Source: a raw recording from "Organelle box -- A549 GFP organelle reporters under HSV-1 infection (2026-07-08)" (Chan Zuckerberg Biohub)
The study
Live A549 human lung adenocarcinoma cells, each well carrying one GFP-tagged organelle marker, were left uninfected or infected with mCherry-tagged herpes simplex virus 1 (MOI 3) and imaged every 3 h on a spinning-disk confocal. For this marker there are 18 uninfected fields (wells A1, D1) and 32 infected fields (B1, C1).

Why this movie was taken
It is one uninfected control field, for comparison with infected wells, and was not chosen for what it shows. Top left: GFP-SEC61B (endoplasmic reticulum), a maximum projection that may not span the cells' whole depth. Top right: label-free phase, one plane. Bottom left: virus mCherry channel, one plane. Bottom right: Hoechst (DNA), one plane. Seven frames, at 0, 3, 6, 9, 12, 15 and 18 h after virus was added to the infected wells; 0.351 µm per pixel. Contrast is fixed, gamma 0.7, and the brightest parts can saturate. Bleaching, drift and focus are uncorrected. Cells can move, divide or detach unseen between frames. Fields of one well may overlap and are not independent replicates.

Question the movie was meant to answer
Without virus, do the ER reporter, cell shape, nuclei and cell number change over 18 h, and is there any signal in the mCherry channel?

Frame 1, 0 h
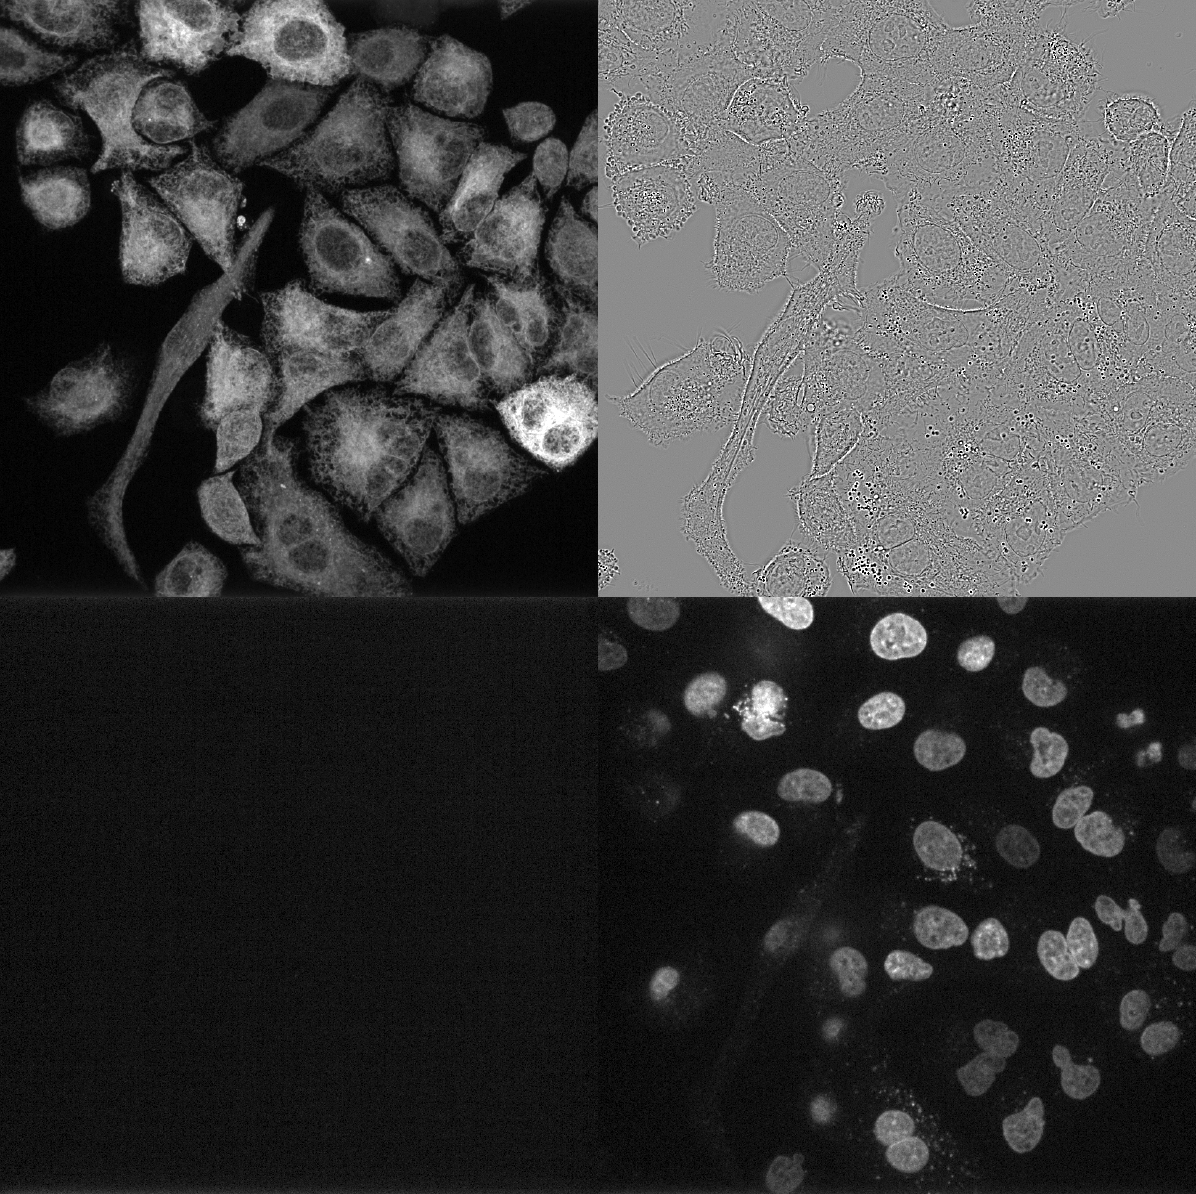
These A549 cells are an epithelial line derived from lung adenocarcinoma, and GFP-SEC61B marks their endoplasmic reticulum. SEC61B is a tail-anchored subunit of the translocon, the channel through which new secretory and membrane proteins enter the ER. Because the ER is continuous with the nuclear envelope, the reporter fills the dense perinuclear ER, thins into a lacy network toward the cell edge and rims many nuclei. Herpes simplex virus makes its glycoproteins in the ER and buds through the nuclear envelope, so this well shows how much these structures change without it.

At the start most cells look healthy and in interphase. They are spread in flattened patches with open space between them, and none shows a clear mitotic figure. Reporter level differs severalfold between neighbours, probably reflecting uneven expression and cell thickness. One very elongated cell carries a dim, fine-textured ER. Several cells appear binucleate and some nuclei are lobed, as is common in this aneuploid line. The most intensely Hoechst-stained chromatin, ringed by specks, belongs to one of these: SEC61B outlines two nuclei in an intact ER, so the strong stain alone does not mark a dying cell. Two adjoining small cells hold compact, irregular nuclei of only about 45–50 µm², either daughters just out of mitosis or cells in decline. A few clumps of blurred vesicles lie over the layer, perhaps cell debris. Dark phase granules cluster in some cells, perhaps lipid droplets or lamellar bodies. The mCherry channel shows no cell-shaped signal, as expected without virus.

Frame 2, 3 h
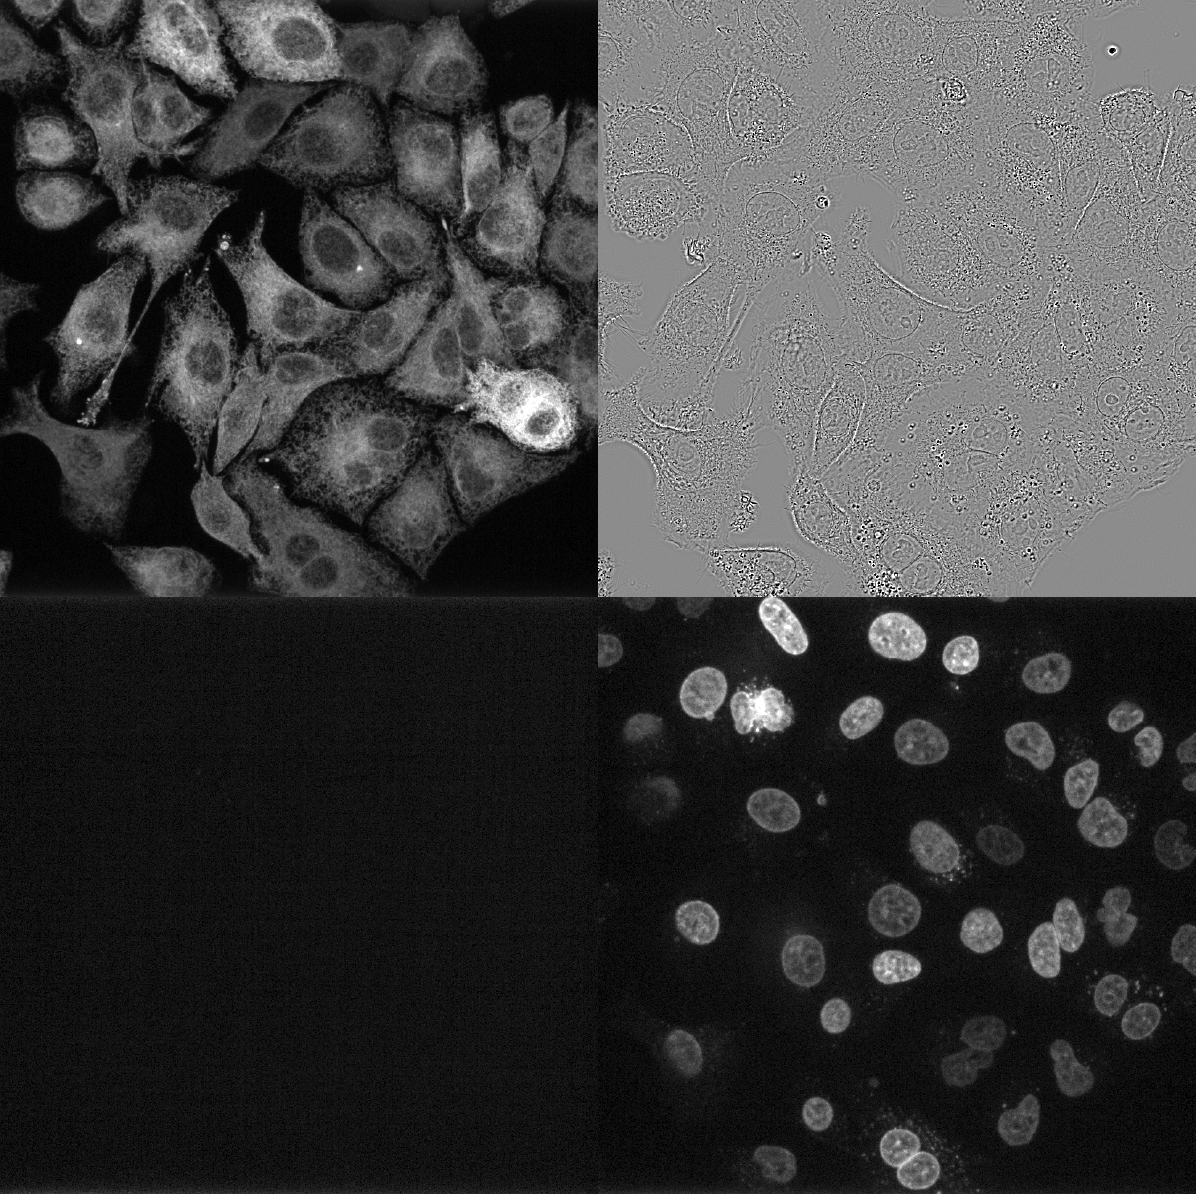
Without virus, these cells mainly migrate and respread. The elongated cell is no longer recognisable, but a broad cell with similarly dim, fine-textured ER now lies near its former lower end. Both show the same faint cytoplasmic Hoechst haze, so it may be the same cell after shortening and flattening, though 3 h is too long to be certain. A neighbour has put out a thin process whose ER ends in beads. Its nucleus appears to have moved about 14 µm in roughly the direction the process points, so this is more likely a leading process than a tail. The brightest binucleate cell has shifted and pushed ragged ER projections over its neighbours, so the network is being remodelled as cell edges move.

The two small irregular nuclei have roughly doubled in area, to about 105 µm², and become smooth in flattening cells. They are therefore most likely daughters just out of mitosis, reassembling their nuclei. The intensely stained binucleate cell still has an intact ER. The ER elsewhere looks reticular and perinuclear, and mCherry remains at background.

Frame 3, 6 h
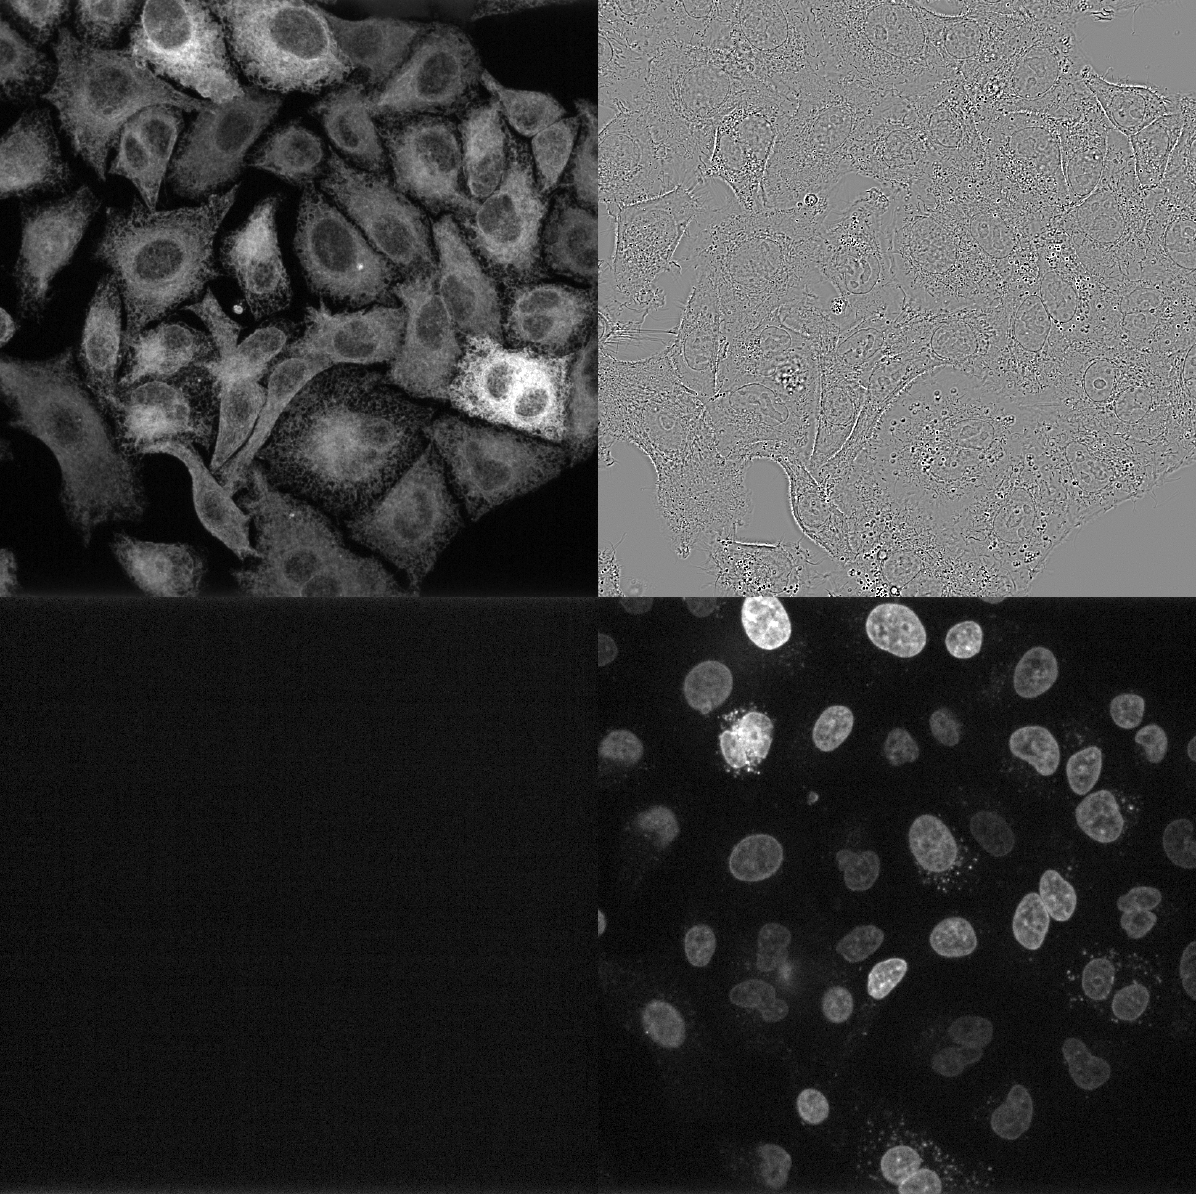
The uninfected cells are proliferating. Beneath and beside a clump of vesicles with a blurred DNA haze, one large cell has been replaced by two smaller neighbours, each with a dim, lobed nucleus and dense ER gathered on one side. A second large cell near the top has likewise given way to two small cells, its nucleus of about 250 µm² replaced by two of about 110 µm². Both pairs are probably daughters, with mitosis falling unseen between frames. A third pair may have come from the broad cell near the centre, though movement makes that less certain. The lobing fits nuclei still reshaping after mitosis, while the ER, which is partitioned between daughters rather than built anew, is respreading.

The long beaded process is gone, and its cell's nucleus has moved nearly 20 µm toward where it pointed, as if the body had followed it. The intensely stained binucleate cell is now narrower but keeps a continuous ER around both nuclei. Elsewhere the ER remains reticular, and mCherry stays at background.

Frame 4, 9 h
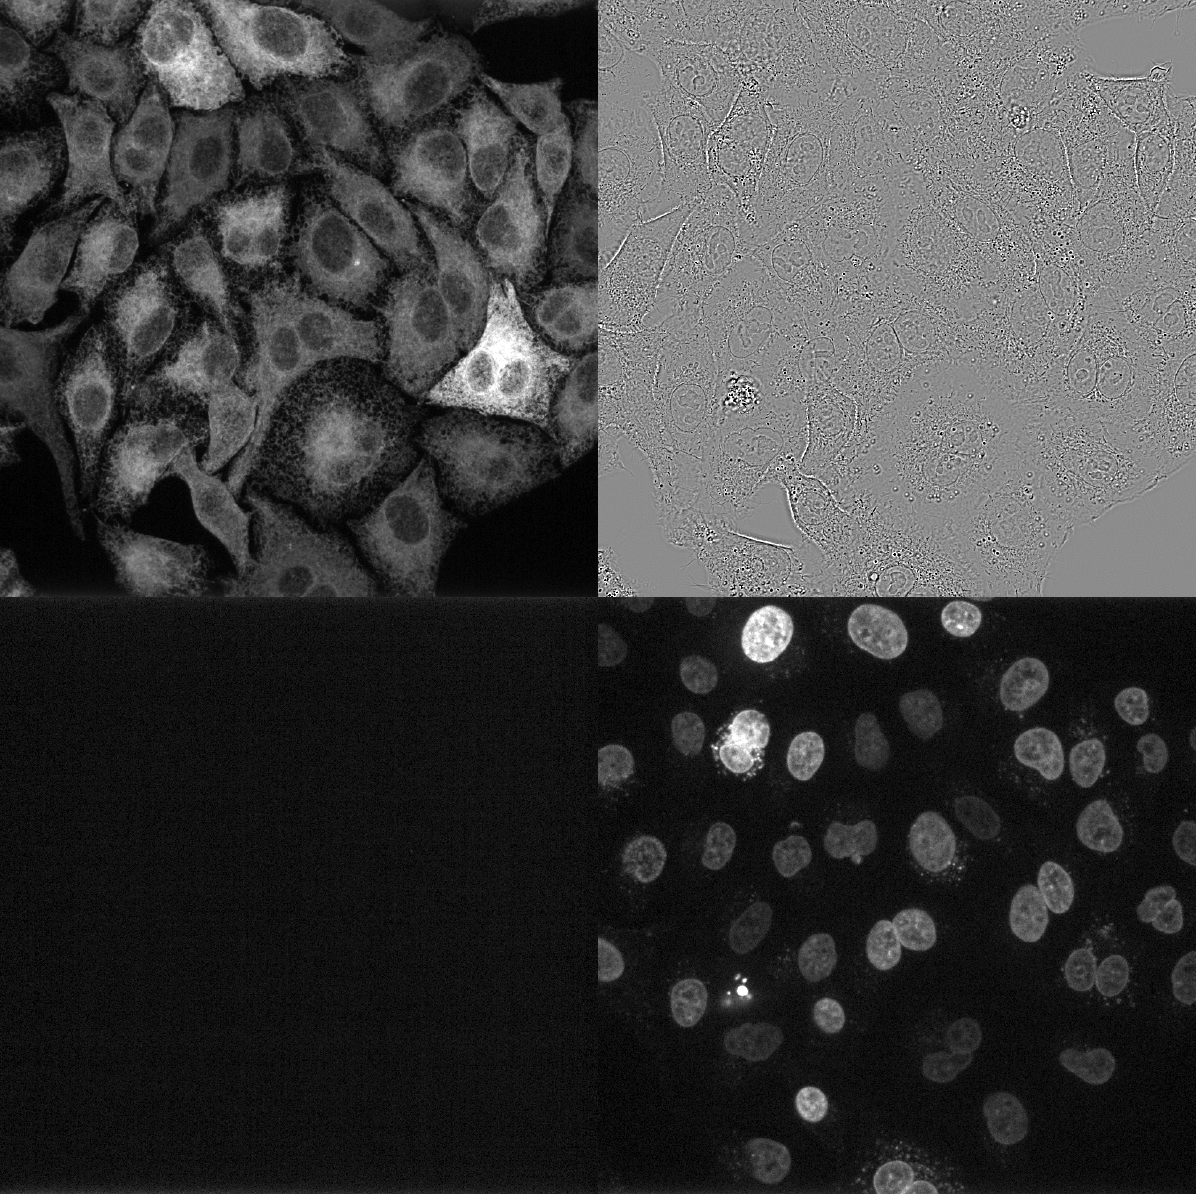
The uninfected culture keeps dividing. Two more large cells have each been replaced by two smaller ones, one in the upper left and one left of centre. Nuclei of about 245–265 µm² have given way to pairs of about 145–155 µm², so mitosis probably again fell between frames. The likely daughters near the top from 6 h now have larger nuclei, about 175–190 µm², and wider ER, consistent with early G1 regrowth and respreading.

Death also occurs without virus. The vesicle clump holds small, intensely Hoechst-stained fragments where there was only blurred haze, and has little SEC61B signal. It is probably an apoptotic remnant lying on the layer and newly in focus, so the death itself may be older than this interval.

The broad, dim cell has narrowed, its nucleus moving about 30 µm away from a long trailing process, so migration alone can restructure its ER within 3 h. Near the centre, two nuclei that lay about 30 µm apart now touch within one continuous sheet of ER. Overlapping neighbours, a single binucleate cell drawing its nuclei together, or cell fusion could each explain this. mCherry stays at background.

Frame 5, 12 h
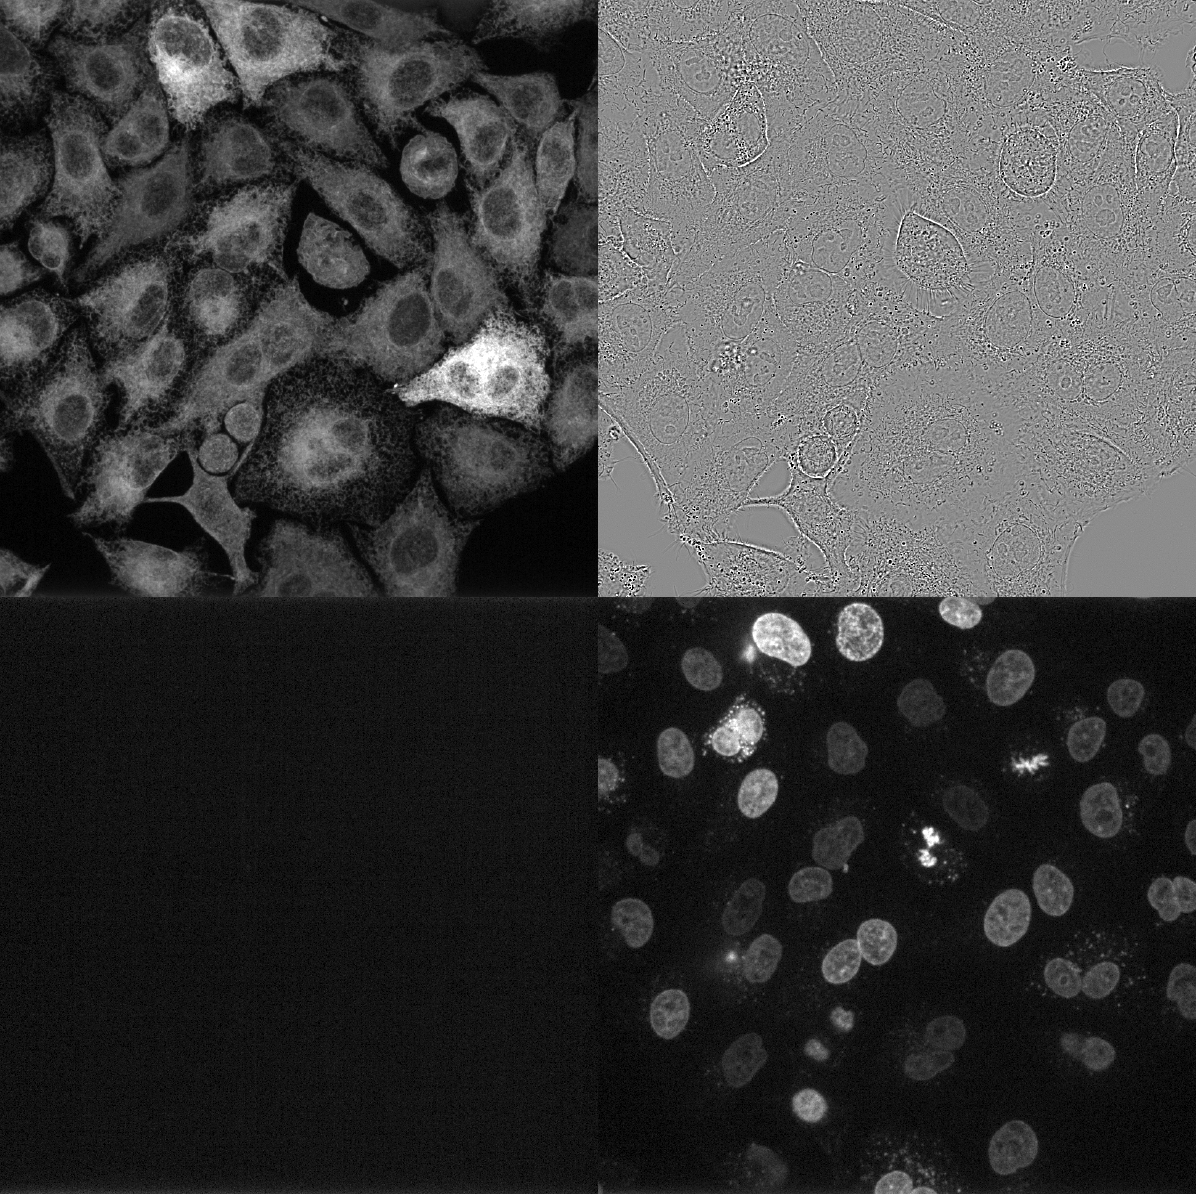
Cell division is now caught directly, supporting the mitoses inferred earlier. A cell at upper right has rounded up and gathered its chromosomes into a ragged plate, consistent with metaphase. SEC61B over the plate is about half that in the surrounding cytoplasm and gathers in a brighter patch beside it; the interphase nuclear rim and lacy periphery are gone. In other animal cells the nuclear envelope is absorbed into the ER at mitotic onset [PMC11239909], and the spindle occupies a zone free of ER [PMC10336565].

Beside the broad cell, one small cell has been replaced by two round cells with compact chromatin, about 40–46 µm², probably daughters just past telophase. Their ER has yet to respread.

Near the centre, a formerly spread cell has pulled back, leaving retraction fibres. Its dense chromatin lies in two irregular clumps and its ER is mottled. Prometaphase or early anaphase seems likely, but the incomplete rounding leaves abnormal mitosis or apoptosis possible.

A second intensely stained DNA deposit without a cell outline appears beside a bright nucleus at the top, probably debris from another dead cell settling into focus. Rounding, ER reorganisation and chromatin condensation thus occur without infection. Interphase neighbours keep reticular ER, and mCherry stays at background.

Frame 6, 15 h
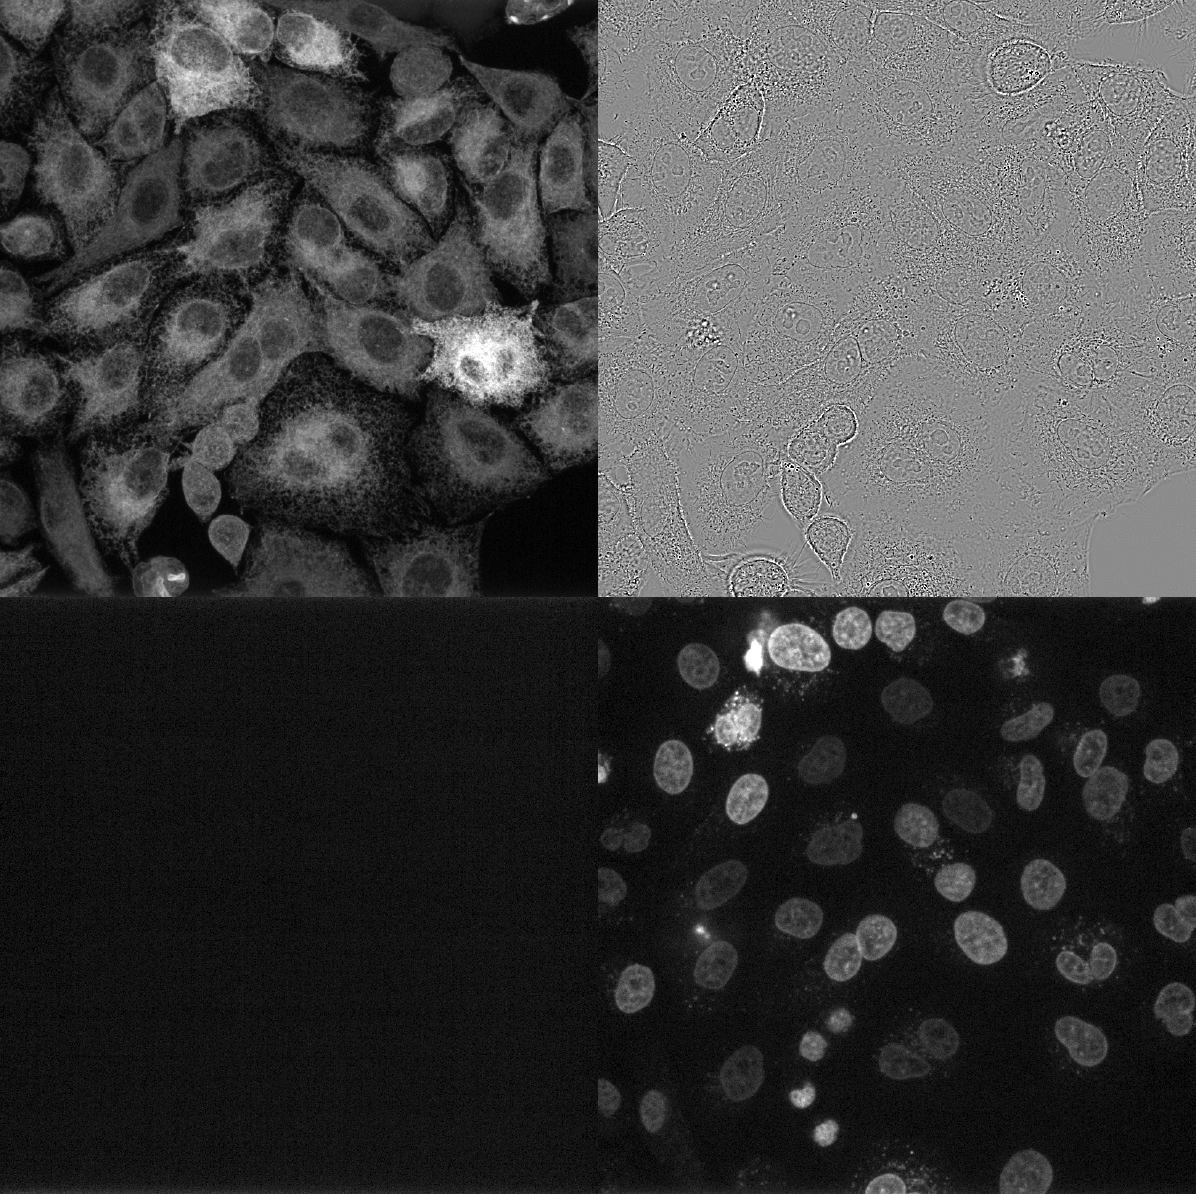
The dividing cells have completed mitosis and are rebuilding interphase ER. The metaphase cell at upper right has given way to two daughters with narrow nuclei and dense ER beside each. The retracted cell near the centre has also become two cells with smooth, oval nuclei, so it was in mitosis and the apoptosis alternative is unlikely. A very bright cell at the top has been replaced by two similarly bright ones, as expected if daughters inherit both ER and reporter.

The two small round cells next to the broad cell are still rounded after 3 h, with nuclei only slightly larger at about 50–70 µm². They are leaving mitosis slowly at best; slow respreading, weak adhesion or early decline are possible. The spindly cell beside them has been replaced by two small cells with compact nuclei of about 50 µm², probably its daughters.

Two more cells have rounded, one at upper right with ragged chromatin, probably mitotic, and one at the lower edge whose chromatin lies outside the Hoechst plane. In the lower cell SEC61B is concentrated in two straight bars, the brighter about fourfold above the rest of the cell, perhaps tightly stacked mitotic ER, though tagged-protein overexpression could contribute. The DNA deposit at the top is larger and still lacks a cell outline, as expected of debris. mCherry remains at background.

